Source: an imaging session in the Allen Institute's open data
# After an eye movement, a repeated picture excites visual cortex as much as a changed one, but in a different pattern

A mouse is rewarded with water for noticing when a flashing picture changes. Its visual cortex seems to offer an easy solution: neurons respond weakly to a repeated picture and strongly to a new one, so the animal could lick whenever activity jumps.

In the patch of cortex described here, that rule would often fail. A changed picture roughly doubled the number of excitatory cells that fired. So did the same old picture, if the mouse had just moved its eye, and the eye jumped about once every three seconds. The mouse was not fooled. The two surges differed in which cells took part. The same layer also lost about two thirds of its response when the mouse began to drink, and many cells that were nearly silent throughout the task came alive for a film.

## The circuit and the experiment

Layer 2/3 of primary visual cortex receives signals relayed from the eye through the thalamus and layer 4, and sends its output to higher visual areas. Its excitatory cells fire sparingly, held in check by local inhibitory neurons. They also receive input about the animal's own movements and arousal.

This Allen Institute session followed 429 excitatory cells, 175 micrometres deep, in one head-fixed, 97-day-old female mouse. The cells carried the slow calcium indicator GCaMP6s and were imaged 31 times a second. Here a cell "fires" when it produces a clear calcium transient of its own, above the glow of the surrounding fibres. Isolated spikes probably go unseen, so the counts are lower bounds.

For an hour, one of eight natural pictures flashed for 250 ms every 750 ms, with grey in between. The picture occasionally changed, and a prompt lick earned water; premature licks postponed the change. About 4% of flashes were omitted. The mouse had seen these pictures in 12 earlier sessions, but omissions in only one. It caught 125 of 187 changes (67%) and licked to about 16% of repeats. It ran on its wheel for most of the hour, averaging 21 cm/s. Five minutes of grey screen preceded and followed the task, and ten showings of a 30-second film ended the session.

All measurements come from this one session. Published work and guesses are identified as such.

## 1. A few cells answer each flash, in a stable order

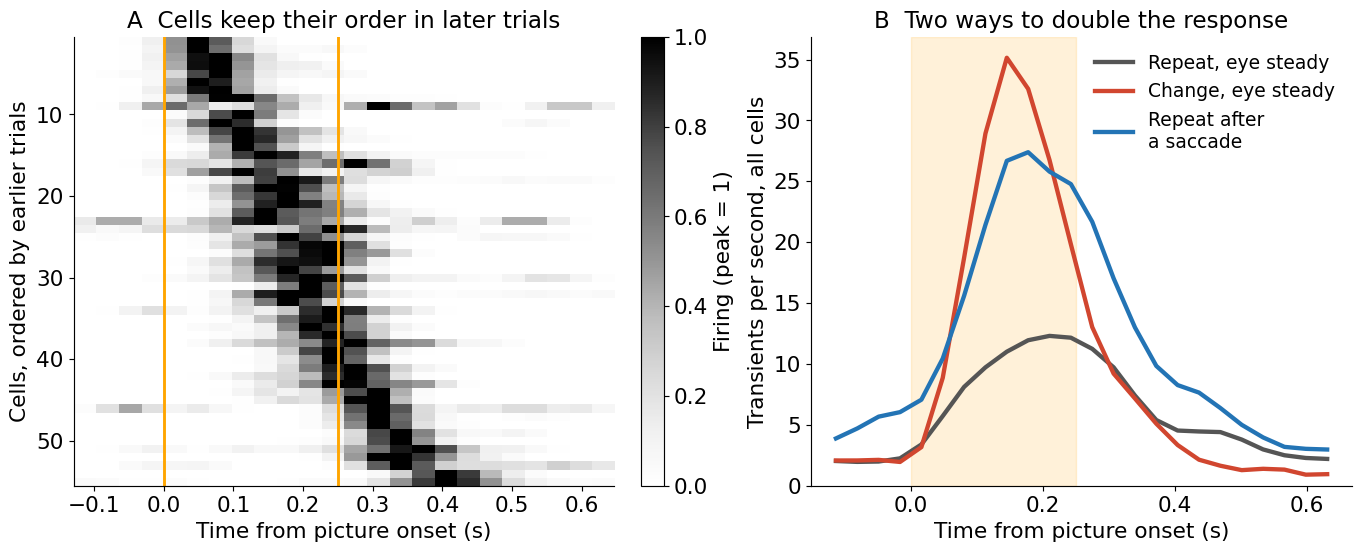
With the eye steady, a repeated picture made an average of 3.6 of the 429 cells fire within 450 ms. This "steady repeat" is the yardstick for what follows. About half the cells fired more often during flashes than between them, but only 57 answered any picture on at least a tenth of its repeats. Of these regular cells, 48 did so for just one picture, and nine answered at least half the time. Cells that preferred the same picture were not clustered. Sparse as it was, the response to a single flash identified the picture on 86% of held-out repeats, where guessing would give one in eight.

Each regular cell had its own moment (panel A; orange lines mark the picture's start and end). Typical firing times, midway through the calcium rise, ran from about 60 to 380 ms after onset, and 16 of the 55 cells that could be timed fired after the picture had gone. The order in earlier trials predicted the order in later ones (rank correlation 0.92).

A quarter-second picture is thus spread over a sequence of cells. The earliest probably follow input from layer 4 closely, and the latest may be responding to the picture's disappearance. A stable order does not show that one cell drives the next.

## 2. A change adds an early burst

With the eye steady, a changed picture recruited 6.9 cells, 1.9 times the number for repeats of the same picture at the same stage of the session. The gain came early (panel B above). It was 2.5-fold in the first 200 ms and about 1.4-fold afterwards. The population's median firing time moved forward from 218 to 172 ms. Yet 35 cells that could be timed in both conditions shifted by a median of only 4 ms. The population response seems to arrive sooner mainly because its early members contribute more.

Some cells favoured the arrival of one particular picture. Picked out on half the changes, they answered 24% of the remaining changes to that picture, 6% of changes to other pictures and 1.5% of its steady repeats.

The probable mechanism is adaptation. Synapses used by the last flash would still be weakened when it recurs, whereas a new picture arrives through rested ones. Hu and colleagues (2021) showed that a model built on such synaptic depression reproduces both neural responses and mouse errors in this task. The memory of the previous picture can then reside in the synapses, without any cell having to keep firing.

## 3. A saccade doubles the response to an unchanged picture

The eye shifted its gaze with 1,176 rapid horizontal jumps, or saccades, during the task. Of these, 91% went in the same direction, and the eye typically drifted slowly back. On 380 repeats, a saccade fell in the last 250 ms of grey before the flash. These flashes recruited 7.4 cells, 2.0 times the steady response (95% interval 1.9 to 2.2). That is as many as a real change. The boost was still 1.8-fold when the eye had settled before the flash.

The boost appeared for all eight pictures and in every third of the session. It grew with saccade size, from 1.6-fold for the smallest third to 2.7-fold for the largest. It remained at matched pupil size and running speed, though it shrank to 1.6-fold during the fastest running. The brain moved little during saccades.

Two mechanisms probably contribute. First, a shifted eye places the picture on different receptive fields, whose inputs are less adapted. Comparing flashes at the same eye position reduced the boost to about 1.5-fold. In nearly 300 further saccades the eye flicked out and almost straight back. Just before a flash these gave only a 1.4-fold response, and early in the grey gap no boost at all.

Second, the movement itself seems to leave a brief excitation. A gaze shift early in the gap displaces the next picture just as a late one does, yet it gave a 1.6-fold response compared with 2.0-fold. On the grey screen, saccades nearly doubled firing before the task, and raised it by a quarter afterwards. During the task, a saccade without a following picture added only about 0.6 to 1.4 cells, against 3.7 when a picture followed. An out-and-back saccade added about 1.5 to a flash. The movement thus seems to supply a cell or so, and the displaced picture the larger remainder.

Other work supplies a candidate pathway. Miura and Scanziani (2022) found that the pulvinar, a nucleus of the thalamus, sends a non-visual saccade signal to the superficial layers of mouse visual cortex. King and colleagues (2023) found saccade responses in about 9% of imaged visual cortical neurons. This session cannot identify the source, and even on a grey screen a saccade moves the monitor's edges across the retina.

## 4. The pattern of cells separates a change from a saccade

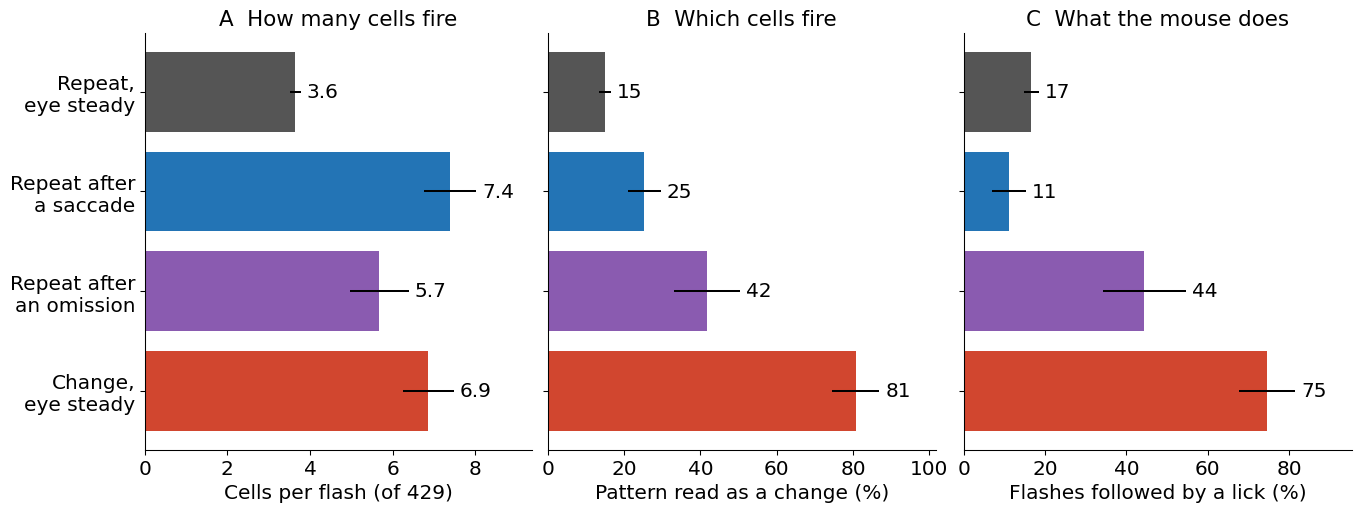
The mouse licked to 75% of changes seen with a steady eye and to 17% of steady repeats. After a saccade it licked to only 11% of repeats (25 of 223), although the layer was as active as for a change. Its running speed and the time since its last lick would have predicted 17%. The figure shows these averages with 95% intervals.

The cells carried the information needed to avoid the mistake. The pattern of extra firing across cells and pictures was reproducible between separate sets of changes (correlation 0.69) and of saccades (0.60). Between changes and saccades it correlated at only 0.22. The cells that favoured one picture's arrival answered just 5% of its repeats after a saccade. On a scale where 0.5 is chance and 1 is perfect, the number of active cells told the two events apart with a score of 0.53, or 0.64 in the first 260 ms. The pattern scored 0.91 on held-out flashes.

Consider a downstream neuron that weighs each cell's firing in those 260 ms. A model of such a reader was trained only on changes and steady repeats, and set to raise false alarms on 15% of the repeats, about as often as the mouse. It flagged 81% of held-out changes but only 25% of repeats after a saccade. Merely counting cells flagged 62% and 43%.

Omissions gave a second test. The missing flash left the layer quiet, with about one cell firing, although two or three cells became active late in the lengthened gap. The picture that followed recruited 5.7 cells, fewer than after a saccade, and only 1.3 times the steady response if the eye stayed still. Yet the model flagged 42% of these flashes (up to about 60% in other versions of the model), and the mouse licked to 44% (40 of 90). Hu and colleagues also reported licks after omissions, as expected if a longer pause lets adapted synapses recover. A pause may partly restore the pattern of a new picture, whereas a saccade creates a different one.

The match to behaviour is incomplete. Saccades raised the model's false alarms while lowering the mouse's. The mouse also caught only 12 of 25 changes that came within half a second of a saccade, compared with 71% when the eye was steady. That difference is uncertain once picture identity is allowed for (p = 0.08). One guess is that later circuits discount vision briefly after each saccade, which could prevent false alarms without reading the pattern.

## 5. The layer reports the change whether or not the mouse acts

The first clear sign of a decision was in the legs. On successful trials, running speed had halved by a median of 295 ms after the change, while the first lick came at 580 ms. The faster the mouse was running, the later it licked (rank correlation 0.74), but the time of braking hardly depended on speed (0.13). Much of its apparent reaction time was probably the time needed to stop. Fifteen changes drew a lick that just missed the deadline.

The cells distinguished changes from repeats by 230 ms, with a score of 0.92, early enough to contribute to the braking. They said little about the choice on a given trial. Rewarded changes evoked 2.1 times the steady response, and 35 changes that drew no lick for at least 1.5 seconds evoked 1.8 times. Within the same picture there was no detectable difference (p = 0.86).

Nor was there a surge before mistaken licks. Repeats that drew a lick recruited 4.0 cells, and those that did not recruited 3.9. Graded fluorescence leaned faintly towards the change pattern before these errors (score 0.56), but the clear transients did not. The pattern thus partly tracks which kinds of flash tempt the mouse, without predicting individual lapses. Those probably arise downstream, or in parts of the visual field that this small patch does not cover.

## 6. The layer goes quiet when drinking begins

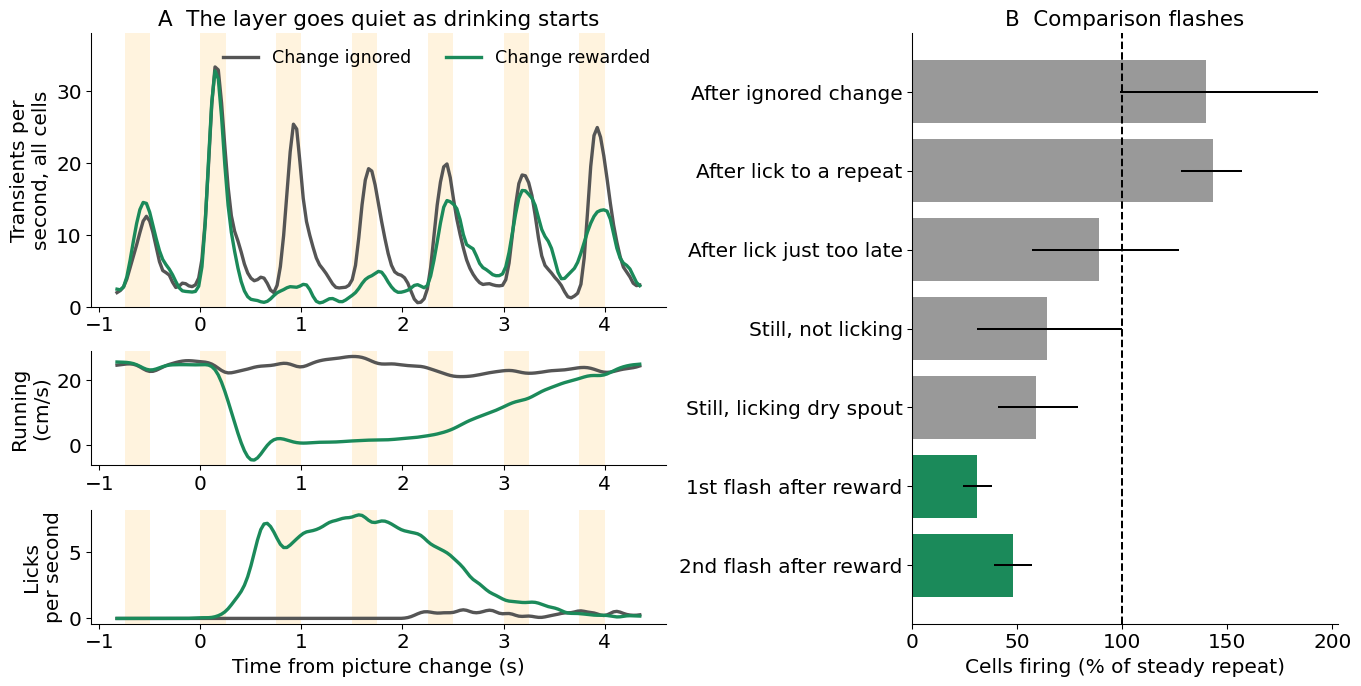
The pictures kept flashing while the mouse collected its water, but the cells largely stopped answering. The first flash after a reward recruited 1.1 cells, 31% of the steady response (interval 24 to 38%). The second reached 48%. Of 39 cells active enough to judge, 38 fired less, and no cell was significantly excited. The picture could be identified from only 46% of those first flashes. By the third or fourth flash, as drinking ended and saccades resumed, the response was back.

This dip could be mistaken for adaptation to the new picture. However, after an ignored change the second showing still evoked 140% of the steady response, or 121% with the eye steady. A brief stop to lick at a repeat gave 143%, or 111% with the eye steady. The narrow misses are the closest comparison, because the mouse saw a change, braked and licked, but received nothing and soon ran on. The next flash evoked 89% of the steady response in 14 such cases, against 44% after the slowest rewarded licks (p = 0.008).

Stillness may explain part of the dip. With the eye steady, flashes evoked 64% of the steady response while the mouse stood without licking, and 59% while it stood licking a dry spout. These 15 and 28 flashes come from few pauses, so the drop is uncertain. Running is known to raise such cells' visual responses (Pakan and colleagues, 2016), although here faster running brought no larger response. And when the mouse was still standing, eye steady, at the third flash after water, the response had already recovered to 68%.

The eye stayed open and the pupil narrowed by only 3%. Saccades ceased completely: none occurred between 0.25 and 1.5 seconds after any of the 125 rewarded changes, where about 50 would be expected. Drinking also shifted the brain slightly and dimmed resting cells by 3%, too little to hide large transients, which fell to 24%. The first dip was similar with small and large shifts. The second was deeper with large shifts, so movement may contribute there.

A plausible reading is a loss of the excitation that accompanies running, plus a further second or so of suppression linked to consuming water. Frontal axons in visual cortex carry licking signals that are modulated by reward (Broom and colleagues, 2022). That they recruit local inhibition here is a guess.

## 7. The response thins over the hour, but the silent cells can still fire

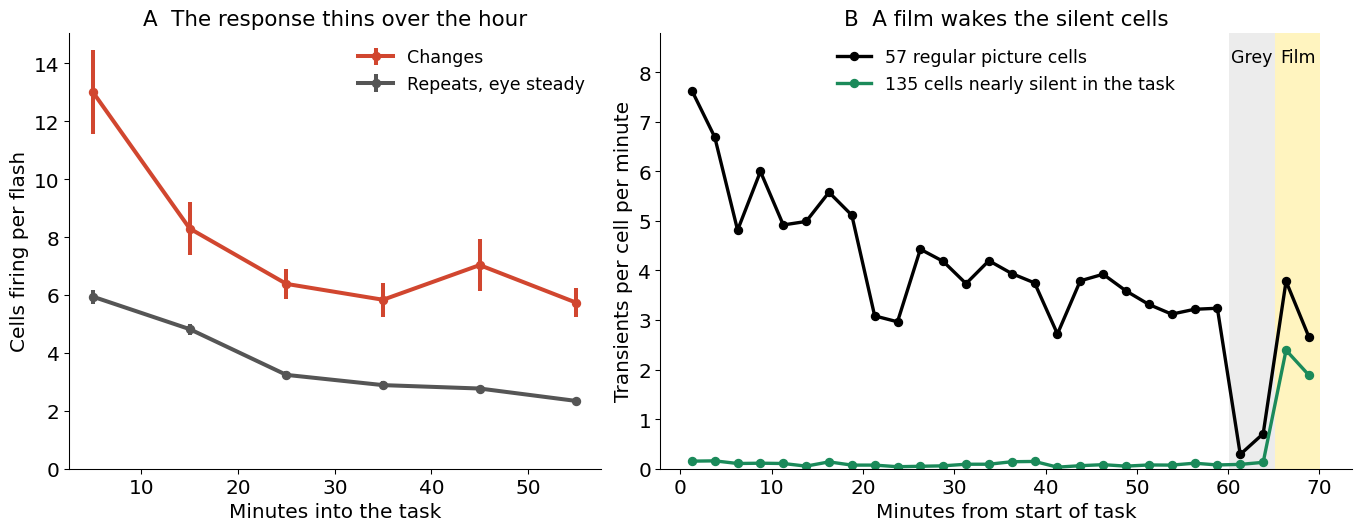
Steady repeats recruited 5.9 cells in the first ten minutes and 2.3 in the last ten. Changes fell from 13.0 to 5.7, preserving their roughly twofold advantage. The 12 most dependable pairings of cell and picture kept 79% of their firing from the first third of the task to the last, while the rest kept 39%. A uniform weakening would look similar, because weak responses drop below detection first.

The mouse was not losing interest. Its success rate rose from 53% in the first third to 71% in the last, and its pupil widened. It also ran faster, but the decline was nearly as large at matched speed, and overall brightness fell by only 4%. Picture identification slipped only from 89% to 84%. Slow habituation is one explanation, but firing on the grey screen also halved from before the task to after it, suggesting a more general loss of excitability. Focus drift may contribute, since the field slid sideways by about a cell's width.

The film then drove cells that the task had left unused. Average firing rose from 1.1 to 2.6 transients per cell per minute. A group of 135 cells had fired no more than 12 times in the whole hour and stayed quiet on the grey screen. During the film their rate rose from 0.09 to 2.1 per minute. In all, 139 cells fired at the same moment of the film in at least four of ten showings, against 17 expected by chance, and 51 of them came from the nearly silent group. Firing remained high through the last seven showings, when the mouse sat still with a smaller pupil.

A cell's activity in the task said almost nothing about its activity in the film (rank correlation 0.06). Cells were found by their activity, so any silent throughout are missing, which inflates the quiet group's rise and lowers this correlation. In those that woke, silence had mostly reflected what was on the screen. The film offered motion, many more scenes and less familiarity, and this session cannot separate those. Familiarity is known to alter the activity of inhibitory cells in this layer during this task (Garrett and colleagues, 2020).

## What this suggests about the circuit

In this mouse, the number of cells answering a repeated picture varied more than sixfold, from 1.1 just after a reward to 7.4 just after a saccade. A real change in the world fell inside that range. Total activity in this patch therefore says as much about what the animal has just done as about what is on the screen. The most dependable evidence of a change lay in which cells fired during the first quarter of a second. Whether downstream areas read that pattern would have to be tested by manipulating the cells.

